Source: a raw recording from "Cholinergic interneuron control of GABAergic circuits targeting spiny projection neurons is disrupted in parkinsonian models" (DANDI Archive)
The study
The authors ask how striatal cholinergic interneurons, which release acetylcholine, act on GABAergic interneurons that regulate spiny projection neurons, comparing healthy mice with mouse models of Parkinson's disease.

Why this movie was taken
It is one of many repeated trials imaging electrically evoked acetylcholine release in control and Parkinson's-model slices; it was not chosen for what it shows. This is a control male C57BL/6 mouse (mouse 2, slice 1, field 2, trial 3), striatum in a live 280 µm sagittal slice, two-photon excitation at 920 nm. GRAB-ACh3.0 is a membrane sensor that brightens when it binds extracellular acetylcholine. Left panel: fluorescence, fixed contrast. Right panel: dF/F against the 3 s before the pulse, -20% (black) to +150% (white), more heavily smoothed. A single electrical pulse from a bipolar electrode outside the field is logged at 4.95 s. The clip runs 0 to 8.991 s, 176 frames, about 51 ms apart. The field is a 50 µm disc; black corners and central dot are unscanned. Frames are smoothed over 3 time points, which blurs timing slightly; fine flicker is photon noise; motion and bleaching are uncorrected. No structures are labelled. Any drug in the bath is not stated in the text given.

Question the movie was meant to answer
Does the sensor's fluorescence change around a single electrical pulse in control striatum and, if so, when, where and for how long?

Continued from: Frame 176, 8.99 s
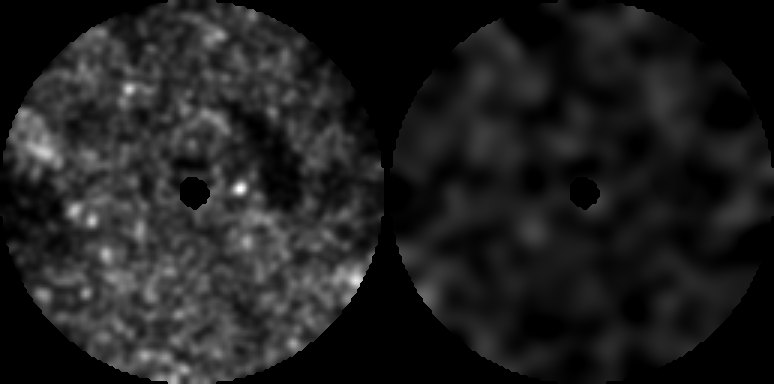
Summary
Striatal cholinergic axons release acetylcholine from many varicosities, diffusion and acetylcholinesterase clear it, and GRAB-ACh3.0 reports what reaches surface membranes. From 0 to 4.83 s the tissue showed no coordinated release. Most weak local dF/F changes lasted no longer than frame smoothing allows, so I read them as noise; one patch that held about 25% dF/F from 0.41 to 0.77 s is an unexplained exception. A broad rise began in the frame labelled 4.88 s, strengthened at 4.93 s and stayed highest at 4.98-5.03 s, averaging about 55% dF/F over the field, with about a tenth of it above 80%. The rim lagged the centre by about a frame, but other control fields do so too, so scan order probably explains it; no front of transmitter is established. The pulse probably excited many cholinergic axons at once. The signal then faded in place, to about 27% by 5.19 s and 2-4% by 5.50-5.55 s, with a decay constant near 0.2 s. This fits brief release, fast clearance and the sensor's unbinding, though neither free transmitter nor enzyme activity was measured directly. After that the tissue stayed near the slow bleaching trend apart from a faint tail of 2-3% to about 6.1 s, with no second release or shared dip. Unsynchronised firing could have continued undetected.

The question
Yes, the sensor brightens around the pulse, and for this trial the movie answers clearly that it does so briefly and widely. Frames at 4.88-5.03 s show the rise and peak, 5.09-5.39 s the decay, and 5.50-5.55 s the near return to rest, about 0.6 s after the pulse. Nearly all the neuropil responds; the elongated dim structure and other poorly labelled areas respond weakly. Timing is answered only partly: 51 ms frames and three-point smoothing explain the apparent start before 4.95 s and prevent an exact onset. One trial cannot show reliability, and without blockers or a non-binding sensor it cannot prove that the whole signal is acetylcholine.

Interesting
1. The neuropil beside one end of the elongated dim structure, along a bright membrane band, reached up to 120% dF/F but lost about the same fraction as its surroundings. Denser release sites or more responsive sensor fit better than slow clearance. Confidence is low to moderate. Averaging trials, saturating with agonist and then staining for cholinergic varicosities (VAChT) would test this.

2. The signal halved within about 0.15 s of its peak. Another field from this mouse decayed as fast, while two fields from another mouse took longer, with time constants of about 0.3 and 0.6 s. The sensor therefore cannot be the slow step in every slice, and local clearance probably differs. In other striatal slices, inhibiting acetylcholinesterase prolonged the single-pulse signal [PMC13449880]. The fast fall is fairly certain, its cause is not. Faster scanning with and without such an inhibitor, plus calibrated sensor off-rates at the same temperature, would separate them.

3. The compact bright spot never clearly brightened with the pulse, although neighbouring bright membrane did. It could be internal sensor, autofluorescent material or unresponsive membrane; it lies near the display's ceiling, so a small response could be hidden. Confidence is low. Emission spectra, sensor-free slices and saturating agonist could distinguish these.

4. The patch at the outer border of the dim structure from 0.41 to 0.77 s outlasted smoothed noise. Spontaneous local release or a small movement of bright membrane are both possible. Confidence is low. Longer unstimulated recordings, with and without tetrodotoxin, would show whether it recurs.

